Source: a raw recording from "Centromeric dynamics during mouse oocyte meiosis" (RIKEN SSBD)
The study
The collection holds confocal time-lapses of mouse oocytes in meiosis, covering SUMO, PIAS ligases, Sgo2 and PP2A at centromeres, and centromeric cohesion.

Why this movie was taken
It is one of several recordings in a set with tagged SUMO1, SUMO2 or SUMO3. The file name suggests it belongs to Figures 1E and S1D-E. This oocyte expresses SUMO2 in its conjugatable (gg) form, going by the folder name; "NG" in the file name may mean the mNeonGreen tag, but this is not stated. No drug or other treatment is recorded. Left panel: fluorescence, a maximum projection of 10 planes 2.7 µm apart, so depth is lost. Green is tagged SUMO2; magenta is unnamed, probably H2B-mCherry (chromosomes). Right panel: transmitted light, middle plane only. The field is 30 µm, 0.085 µm per pixel. There are 64 frames about 10 min apart, 0 to 629.8 min, but 36 are missing and black. The stage at the first frame is not recorded. Whole-field jumps are probably microscope re-centring. Images are smoothed, gamma 0.8, with fixed contrast per channel for this movie alone; a weak channel can show mostly background. Bleaching is uncorrected.

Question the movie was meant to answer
Where is tagged SUMO2 in the oocyte relative to the chromosomes, and does its distribution change over the recording?

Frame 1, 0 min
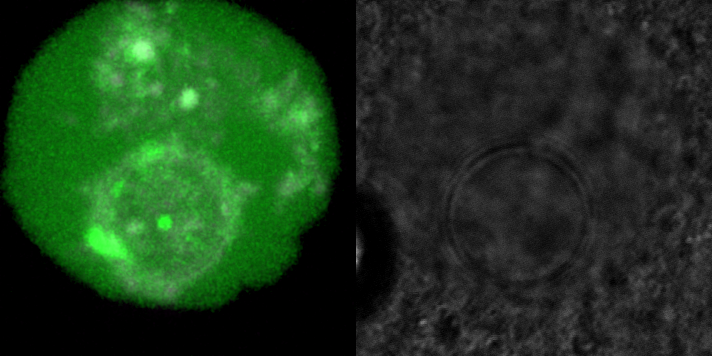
This is a fully formed mouse oocyte still in prophase I, its germinal vesicle (nucleus) intact but dented on one side. The SUMO2-rich disc is the nucleus rather than the whole cell: it spans about 28 µm, against roughly 80 µm for a mouse oocyte, and smooth nucleoplasm gives way to granular cytoplasm in transmitted light. The sharp 12 µm circle inside is the large, compact nucleolus.

SUMO2 is a small protein that E1, E2 and E3 enzymes, including PIAS ligases, attach to target proteins and SENP proteases remove. The gg form exposes the diglycine end needed for conjugation, but fluorescence cannot separate attached from free SUMO2. When meiosis resumes, the nuclear envelope breaks down, chromosomes condense and a spindle separates homologues. The recording asks where SUMO2 goes through such changes.

For now SUMO2 fills the nucleoplasm, while the surrounding cytoplasm is near background, so the envelope is still holding its nuclear pool. Chromatin, by the probable H2B signal, rims the nucleolus and forms clumps elsewhere, and SUMO2 is enriched on much of it. Two bright SUMO2 patches away from the nucleolus coincide with the densest chromatin, as expected of centromeric heterochromatin. The brightest patch, about 3 µm across at the nucleolar rim, and a 1.3 µm focus projected over the nucleolus carry only modest chromatin signal, so they are more likely SUMO-rich nuclear bodies. In other mouse oocytes SUMO marks both pericentromeric heterochromatin and dots in the nucleolus (PMC9194678), but no centromere marker settles it here.

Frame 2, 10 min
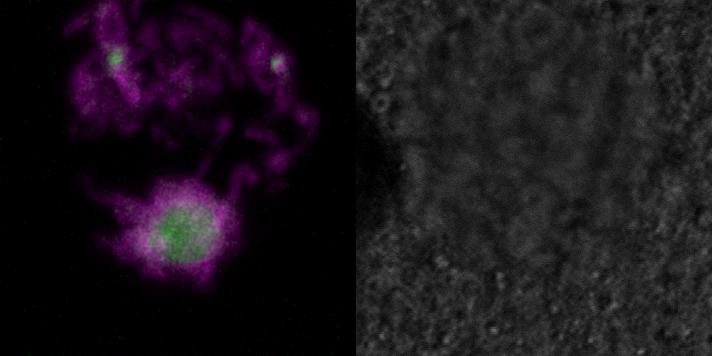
The oocyte has resumed meiosis: its nuclear envelope has broken down within these 10 minutes. The nucleoplasmic SUMO2 is gone, although chromatin stays in view, so lost focus is unlikely. Spreading from a 28 µm nucleus through an 80 µm cell would dilute a mobile pool more than 20-fold, enough to explain the darkness without destroying SUMO2. The first frame therefore probably caught the oocyte on the verge of breakdown rather than in stable arrest.

The nucleolus has lost its sharp outline, as expected when CDK1 activity disassembles it. Chromatin has drawn in around its former site as a compact mass with projecting arms, while other chromatin condenses into threads farther out.

SUMO2 that did not wash out is probably conjugated or tightly bound. It remains in a core about 6 µm wide within this mass, perhaps nucleolar remnant, and in two compact foci on outlying chromatin. These could be clustered centromeres or persisting SUMO bodies.

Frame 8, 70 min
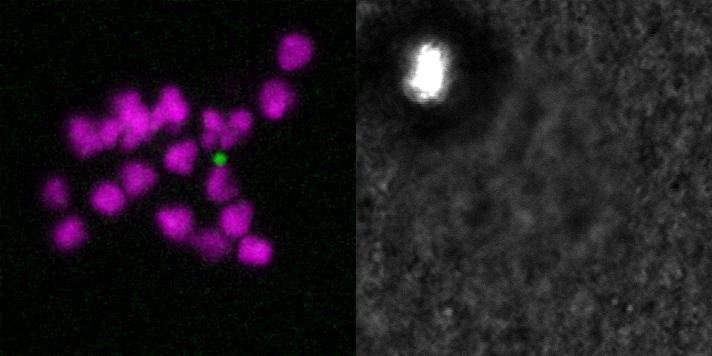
Over this hour the oocyte has condensed its chromatin into separate meiosis I chromosomes: the mass around the former nucleolus has come apart and the threads have shortened into about 17 resolvable compact bodies, most about 3 µm across. With overlap, that fits the 20 bivalents (paired homologues) of a mouse oocyte, and one shows four lobes. They are scattered over about 27 µm at the widest without a plate, so this is probably early prometaphase I, with spindle assembly under way but not visible here.

The SUMO2 core has gone, consistent with nucleolar disassembly plus SENP deconjugation or dispersal; the missing frames hide when. One compact focus, about 1.3 µm wide, remains between two bivalents, about 0.5 µm from the nearest chromatin. Depth projection can hide a gap but not create this sideways offset, so a persisting SUMO body seems likelier than a centromere cluster. It may descend from an earlier focus. The bivalents themselves keep a much weaker SUMO2 signal, uneven between them and strongest over the crowded row at one side, so some chromosome-bound SUMO2 has outlasted envelope breakdown. It is too faint and diffuse to assign to centromeres.

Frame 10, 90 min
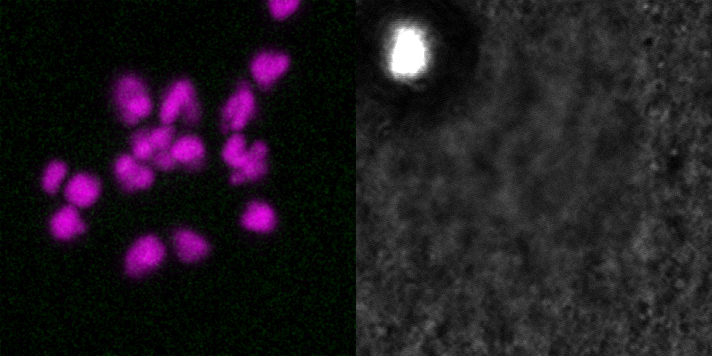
The oocyte is still in prometaphase I, rearranging its bivalents without yet forming a plate. About 16 bodies are now resolvable, one cut off by the field edge, and several neighbours have changed relative positions, so this is more than whole-field drift. Some bivalents now show paired rods or a V shape about 5 µm long. Paired homologues held at chiasmata can look like this as they turn or come under early tension, and projection cannot tell the two apart. A chromosome-poor gap has opened among them. In other mouse oocytes, a growing microtubule ball moves chromosomes outward at this stage, which may be happening here, but microtubules are unlabelled.

The last SUMO2 focus has disappeared within 20 minutes. Its dissolution or SENP deconjugation is likely, though drift out of the imaged depth is possible; gradual bleaching fits poorly with so abrupt a loss. Its disappearance while the bivalents remain supports a transient SUMO body over a stable chromosomal component. The fainter SUMO2 signal over the bivalents is also fading, roughly half of what it was and only just above the gaps between them, so deconjugation or release from chromosomes is probably still under way. A rising faint haze between them may be the dispersed pool.

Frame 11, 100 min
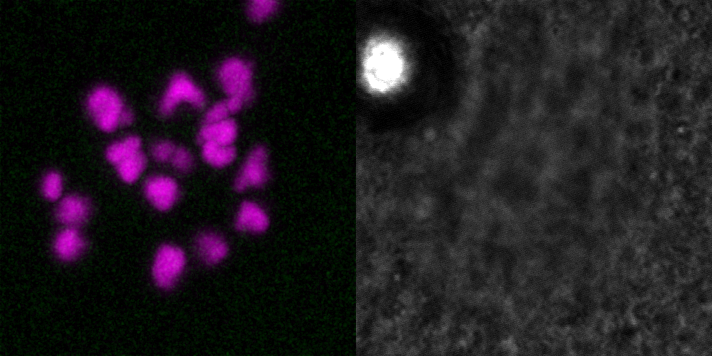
The oocyte stays in prometaphase I, still shifting its bivalents with no plate forming. The crowded central group has loosened: one compact body now sits apart, beside a dimmer two-lobed one, probably a bivalent lying between imaged planes or near the edge of the stack. Nearby, the V-shaped bivalent has widened into a chevron, from its homologues being pulled or simply from turning in depth.

Some motion is shared. Many outer bivalents and the refractile inclusion shift in the same rotational sense by roughly 10°, so the oocyte or its cytoplasm has probably turned slightly. The regrouping at the centre does not fit that turn and more likely reflects microtubules and motors acting on individual bivalents.

A body now occupies part of the earlier chromosome-poor gap, so that gap is weaker evidence for a microtubule ball than I suggested.

Only a trace of SUMO2 remains over the bivalents, visible as a slight average excess over their surroundings rather than as foci. A second frame without the compact focus favours its dissolution over a brief excursion out of depth.

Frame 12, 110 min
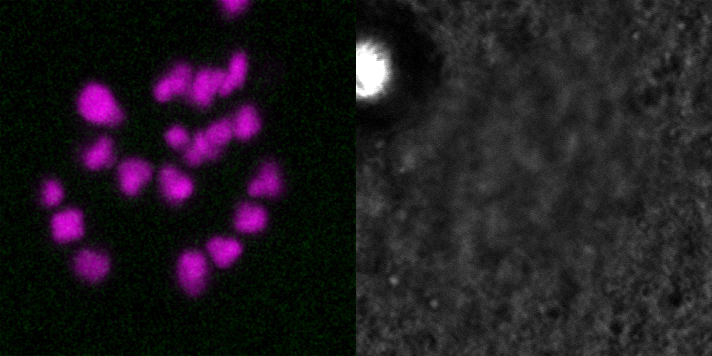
The oocyte is still in prometaphase I, with bivalents spreading apart from one another rather than gathering into a plate. About 18 bodies are now resolvable. The three-lobed body near the centre seems to have given way to two separate ones, and the stacked group beside it has opened into a chain. Its members probably were overlapping bivalents moving apart, since about 100 minutes after envelope breakdown is early for homologue separation, which in mouse oocytes usually takes many hours.

The chevron is no longer recognizable; a rod lies near its place, so turning in depth now explains that shape better than sustained tension.

The outer bivalents and the inclusion again share a slight turn, suggesting that the oocyte or its cytoplasm is rotating. Outer bivalents form a broad arc around a chromosome-poor area. This could be an early step toward the ring-like prometaphase belt known from mouse oocytes, but projection and unlabelled microtubules leave that a guess.

SUMO2 persists over the bivalents only as the same trace, barely above the haze around them. No focus has returned and nothing marks out centromeres as the bivalents rearrange.

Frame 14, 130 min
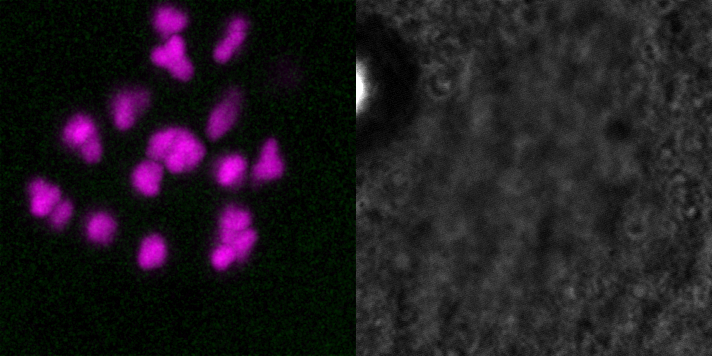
The oocyte is still in prometaphase I, regrouping its bivalents without alignment. The open arc of separate bivalents from 110 min has not held: a tight three-lobed cluster now lies on that side, and two overlapping bodies with a third beside them sit near the middle of the spread. That weakens my suggestion of an emerging prometaphase belt. Individual bivalents cannot be matched confidently across 20 minutes, but this regrouping exceeds a simple shift or turn of the oocyte, so microtubules and motors probably still move them individually.

Two bivalents are elongated rods, one fading toward one end, so tilt through depth could explain its shape as well as tension. A very faint body at the periphery is probably a bivalent leaving the imaged depth.

The chromosome region coincides with smoother cytoplasm bordered by coarser granules, as in the previous frame. A microtubule-rich area excluding organelles could produce this, though so could material left from the former nucleus.

The trace of SUMO2 over the bivalents has weakened further and is close to the detection limit, so chromosome-bound SUMO2 is probably being lost gradually through early prometaphase rather than all at envelope breakdown. The rising haze around them could hide part of it.

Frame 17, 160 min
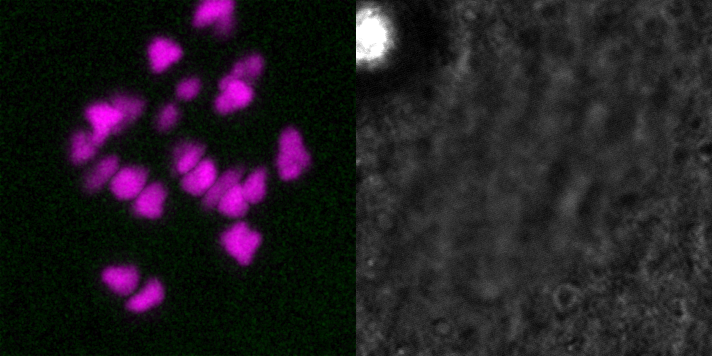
The oocyte has begun to give some of its bivalents a shared orientation. Three neighbouring groups, rows of about three on either side and a central pair, now lie flank to flank, many with their long axes roughly parallel and across the line of the row. Bivalents take this arrangement when homologous kinetochores are pulled toward opposite poles, so a bipolar array may be starting to form from the microtubule ball, plausible about 150 minutes after envelope breakdown. The order is local, however. Across all the bivalents, long axes are aligned no better than at 110-130 min, so chance packing of a few neighbours remains possible, and microtubules are unlabelled.

Congression is incomplete: the rows do not form one plate, and other bivalents remain scattered, one group cut by the field edge. About 20 bodies are distinguishable, near the expected 20 bivalents, although overlap and small, dim bodies make the count uncertain. Wholesale homologue separation is unlikely.

The trace of SUMO2 over the chromosomes no longer stands clear of the haze, even on these aligned bivalents.

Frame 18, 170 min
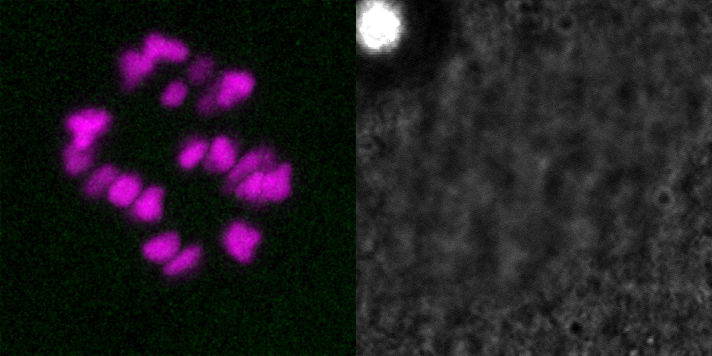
The oocyte has extended a shared orientation to many of its bivalents within 10 minutes, while drawing the outlying ones inward. Alignment of long axes across the group is now clearly stronger than at any earlier time, where at 160 min only a few rows were ordered, so this is the first good evidence for a spindle axis. The most distant pair has moved about 4 µm to the end of one aligned row, its long axes close to parallel with that row. On the opposite side, the central pair has opened out flank to flank and now leads into the other row; the formerly isolated outer bivalent has probably joined there too. Only the lone body between the rows barely moved. These uneven shifts, and only slight movement of the inclusion, argue against whole-oocyte turning and favour microtubule forces.

The chromosome spread has shortened from at least 26 to about 21 µm, forming an interrupted ring around chromosome-poor areas. This revives the prometaphase-belt idea I weakened at 130 min, in which bivalents encircle the spindle, though projection could create the ring and no plate exists.

SUMO2 remains undetectable on these bivalents.

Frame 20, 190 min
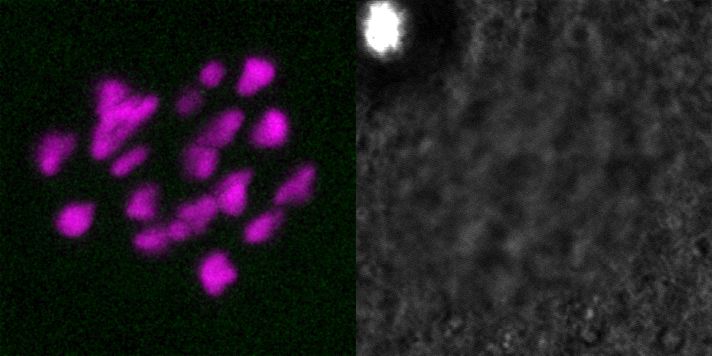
The oocyte is imposing a shared axis on more of its bivalents, but has not brought them to an equator. About eight, both at the edge and in the middle of the spread, now lie roughly parallel, including slender rods 4-5 µm long. Their direction matches that of many bivalents at 170 min, while the refractile inclusion moved little, so whole-oocyte turning explains this poorly. A spindle becoming bipolar and pulling homologous kinetochores toward opposite poles is the likelier cause, plausible about 3 hours after envelope breakdown.

The rows and open ring have broken up, and the spread has widened to about 24 µm. My prometaphase-belt reading at 170 min now looks wrong: with bivalents lying lengthwise in the image, a belt would appear as a band across them, not an open ring. The regrouping probably reflects bivalents moving along unstable microtubule attachments, although these are unlabelled.

Tagged SUMO2 shows no clear signal on even the elongated bivalents.

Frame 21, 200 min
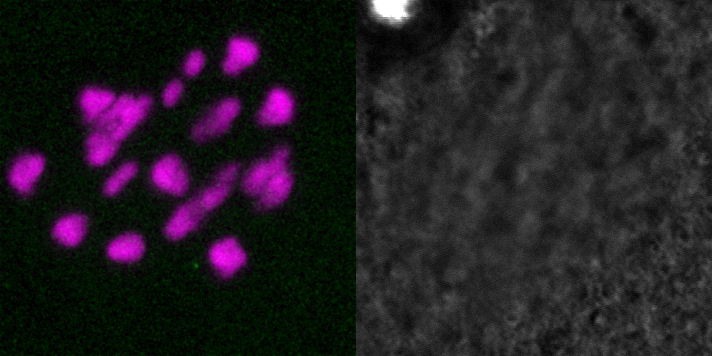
The oocyte is still in prometaphase I, holding the shared bivalent axis while the chromosome group turns and its middle rearranges. Many outer bivalents have moved in the same rotational sense by roughly 10°, and one slender rod has tilted by a similar amount. The refractile inclusion moved in a direction that does not fit this turn, so the chromosomes and their probable spindle may be rotating within the cytoplasm, although re-centring complicates that comparison.

Rotation does not explain everything. The central touching pair has probably parted, and the crowded chain has resolved into a straight file about 9 µm long, along the common axis. This is more likely two or more bivalents end to end than one stretched bivalent. Bivalents strung along the axis instead of side by side across it are not yet congressed, and probably still slide along microtubules.

SUMO2 remains undetectable on chromosomes. One tiny SUMO2 speck, about 1 µm from the nearest bivalent, is about twice as bright as the noise elsewhere, so it is probably a small SUMO particle rather than noise; one frame cannot show whether it lasts.

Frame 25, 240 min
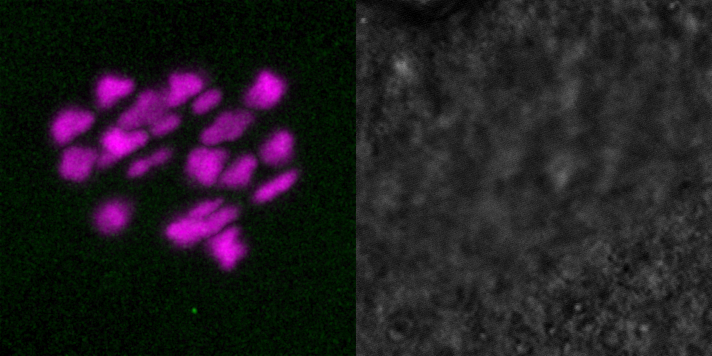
The oocyte is drawing its bivalents closer while keeping their shared axis, so the probable bipolar spindle is gathering chromosomes but has not made a plate about 4 hours after envelope breakdown. The spread has shrunk from about 25 to 21 µm, mostly after 210 min, and the outermost bivalent has probably joined its neighbours. About 19 bodies are distinguishable. Many are parallel rods lying flank to flank, and the end-to-end file has not persisted; a side-by-side stack now lies nearby. This favours homologous kinetochores being pulled toward opposite poles, with bivalents sliding along microtubules, although these are unlabelled. Congression remains incomplete, because the group is still about as long along the common axis as across it.

That axis has turned by roughly 10-15°, probably with the spindle, though whole-oocyte turning cannot be excluded now the inclusion has largely left view.

SUMO2 remains undetectable on chromosomes. A tiny speck about 4 µm from the nearest bivalent stands well above noise, so it is probably a small free SUMO particle; nothing links it to the larger focus lost by 90 min.

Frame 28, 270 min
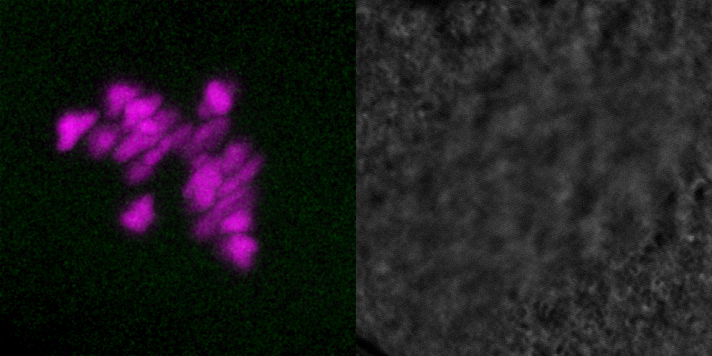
The oocyte is now congressing its bivalents: most have moved into a rough, uneven band about 18 µm long, with many rods lying flank to flank across it. At 240 min the group was about as long along the shared axis as across it; now it is clearly compressed along that axis. This is expected when homologous kinetochores are pulled toward opposite poles and opposing microtubule forces bring bivalents toward the equator. Several slender rods, about 5 µm long, are probably stretched while chiasmata still join the homologues.

Alignment is incomplete, with a lone bivalent well to one side and another displaced on the opposite side. This is late prometaphase I, not a finished plate. The smoother cytoplasm extends along the bivalent axis between coarser granules, consistent with an unlabelled spindle.

SUMO2 remains undetectable on chromosomes, even under probable tension, and the distant speck is gone. Its faint diffuse signal drops near what may be the oocyte edge, hinting at a dispersed cytoplasmic pool, although autofluorescence could contribute.

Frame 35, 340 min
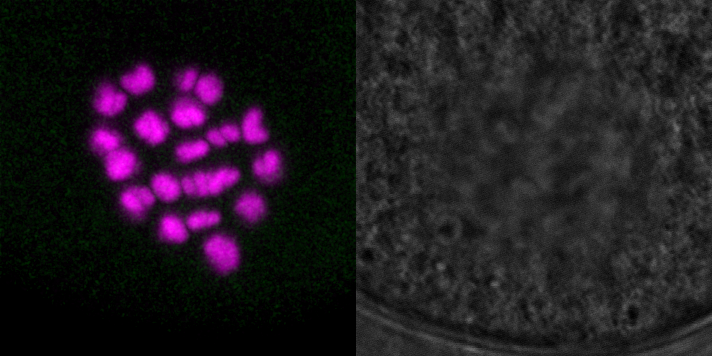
The oocyte has probably finished gathering its bivalents into a plate and then presented that plate nearly face-on. By 300 min the lone bivalent had left its outlying position and the band was tighter. Now about 20 compact bodies are spread across a filled disc of 16-18 µm, similar to the band's length, and most of the slender rods have gone. Stretched bivalents would look short and rounded like this if the spindle axis now points largely through depth.

The smooth cytoplasm has also changed from a swath into a roughly round area ringed by granules, as expected when looking toward a spindle pole. The spindle or the whole oocyte could have turned. Renewed scattering is possible, but it explains the paired changes less well, and the count argues against wholesale homologue separation.

SUMO2 remains undetectable on the bivalents themselves. Its faint haze has gathered over the plate region: it is strongest between the bivalents and falls away toward both the now-visible oocyte edge and the cell interior. That matches the smooth area, so free SUMO2 may fill the organelle-poor spindle zone, or some may be bound there. Loss of light through the surrounding granular cytoplasm could contribute.

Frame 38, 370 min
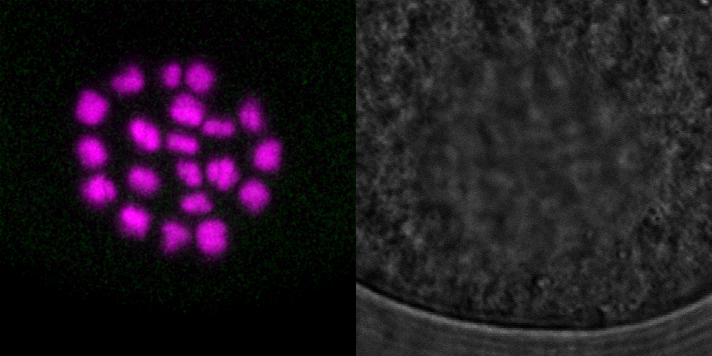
The oocyte is holding its bivalents in a face-on plate and spacing them more evenly, about 6 hours after envelope breakdown. A round disc of about 17 µm has persisted for 30 minutes, favouring a metaphase I-like plate over renewed scattering. It now resolves into 20 bodies, matching the expected bivalents: about 12 around the rim and eight inside. The central chain has opened into two separate bodies, and the bivalent that protruded nearest the oocyte edge has joined the rim. Balanced pulling toward both poles, with mutual crowding or pushing by spindle microtubules, could produce this spacing.

I gave the count too much weight at 340 min: if the spindle points through depth, separated homologues could overlap and still give 20. Intact bivalents nevertheless remain likelier, since no sign of division is seen. The gap to the oocyte edge has hardly changed, so no sideways spindle migration is evident.

SUMO2 shows no foci on these well-separated bivalents, but on average it is now slightly brighter over most of them than in the gaps between. The difference is close to the detection limit and could mark the start of renewed chromosome binding. The haze over the plate region persists.

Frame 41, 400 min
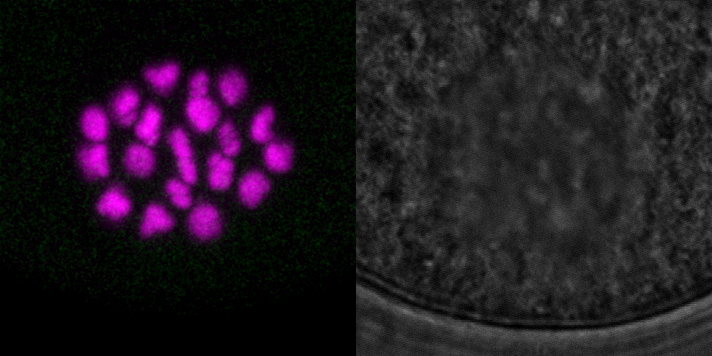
The oocyte is keeping its metaphase I-like plate largely face-on, and the plate has turned as a unit. Most rim bivalents kept their neighbours, including the triangular one, while many shifted in the same rotational sense by roughly 10-20°. That preserved order argues against renewed scattering and suggests balanced attachments. The spindle may have turned about its axis, but the smooth oocyte edge cannot exclude whole-cell turning.

The plate has also become more oval, about 18 by 15 µm, with several inner bivalents now drawn out along its shorter dimension. A modest tilt of the spindle axis would produce both changes, though local rearrangement could contribute. Nineteen bodies are distinguishable; the 5 µm central rod is probably two former neighbours end to end, keeping the count at 20. No homologue separation or approach to the visible oocyte edge is evident about 6.5 hours after envelope breakdown.

The slight SUMO2 excess over the bivalents persists and now shows on every separable group of them, still without distinct foci. Its repeat makes a real but very weak chromosomal pool more likely, though it remains close to background.

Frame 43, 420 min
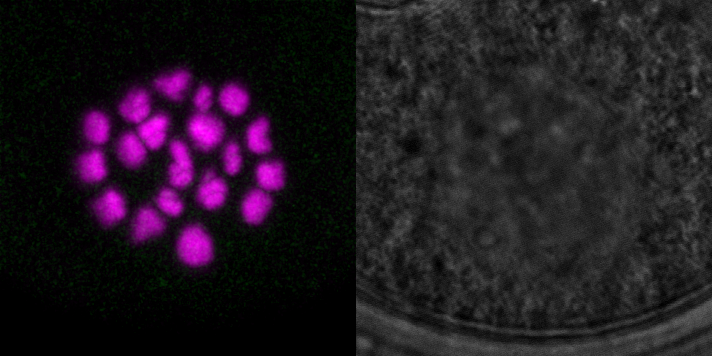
The oocyte is still holding a metaphase I-like plate about 7 hours after envelope breakdown, but individual bivalents keep shifting within it. Most of the rim again turns together, by roughly 5-10°, with neighbours keeping their order. One large rim bivalent has moved outward by about 1.5 µm relative to the rest, and two inner bivalents have come into contact. This fits bivalents oscillating under balanced microtubule pulls, although one displaced along a tilted spindle axis would also project outward.

Several inner bodies look shorter or rounder, and the central rod has shrunk from 5 to 4 µm, suggesting that the spindle axis has tipped back toward face-on. The overall outline is a weaker guide, because its rounding comes mostly from the protruding bivalent. About 19 bodies remain, with no visible homologue separation. The plate as a whole is no nearer the oocyte edge, which shifted along with it.

SUMO2 is still very weak but is now brighter over every separable bivalent group than between them, with a few faint specks on individual bivalents. SUMO2 is probably beginning to return to chromosomes before they separate. No centromere marker shows whether the specks are centromeric, and noise could account for some.

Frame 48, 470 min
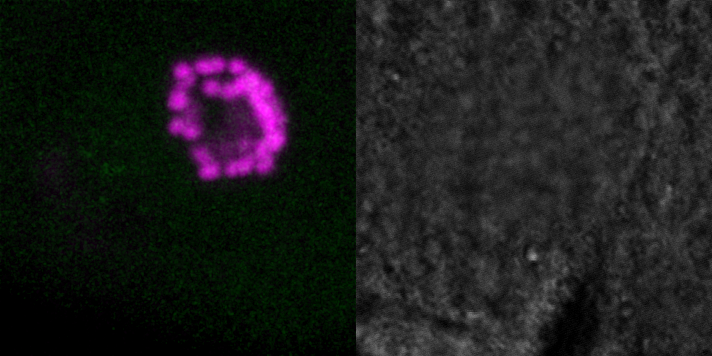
The oocyte has probably separated its homologues: it appears to be in late anaphase or telophase I, roughly 7.5-8 hours after envelope breakdown, a normal time for this. The 17 µm plate of about 3 µm bivalents has given way to a hollow ring about 10 µm wide, made of bodies about half as wide and partly fused along one side. This is expected when separase cleaves arm cohesin and a set of homologues is drawn toward one pole. Two very faint chromatin patches about 14 µm away could be the partner set, mostly beyond the imaged depth. A metaphase plate that simply compacted would less readily explain both, but the separation itself fell in missing frames. The dark cleft near the oocyte edge may belong to polar body formation, though its identity is unclear.

SUMO2 has returned to the chromosomes. It is clearly brighter over the ring than around it, most strongly along the fused side and weakly elsewhere. CDK1 activity falls at anaphase, so the balance may shift from SENP removal toward ligation; that cause is a guess. Several small SUMO2 patches, about twice the local haze, lie between the ring and the faint chromatin, where a spindle midzone would be. The diffuse haze is also more visible, perhaps because imaging depth changed.

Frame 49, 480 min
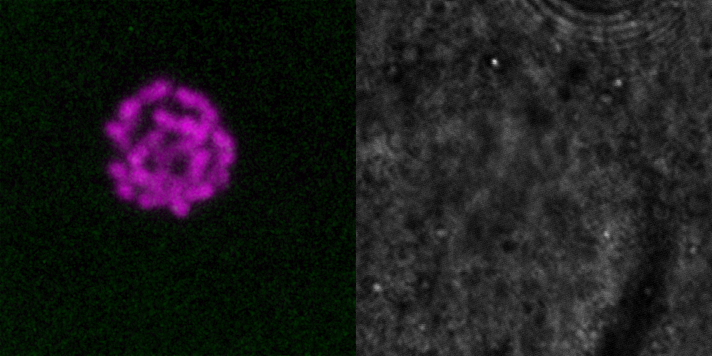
The oocyte keeps its probable post-division chromosomes together and condensed, with no sign of a nucleus reforming. In other mouse oocytes, chromosomes go straight from meiosis I to II without an interphase. The set is still round, at about 11-12 µm, but inner chromosomes now fill much of what looked hollow. A similar inward arm and rim gap suggest the same set. The inner ones were probably partly outside the imaged depth at 470 min, where a faint haze lay inside the ring, so I made too much of its hollowness.

Turning or refocusing would explain this best: both labels are dimmer, the transmitted-light view differs, and the cleft lies in a new direction from the chromosomes. The alternative is that a partner set now overlaps in projection. The faint patches are gone, so separation remains probable but is not strengthened, and no polar body is identifiable.

SUMO2 stays on the chromosomes. It is weaker than at 470 min, as is the chromatin label, but still brighter over the set than around it, with a few small foci on the rim. The midzone patches are not in view, which the changed depth could explain.

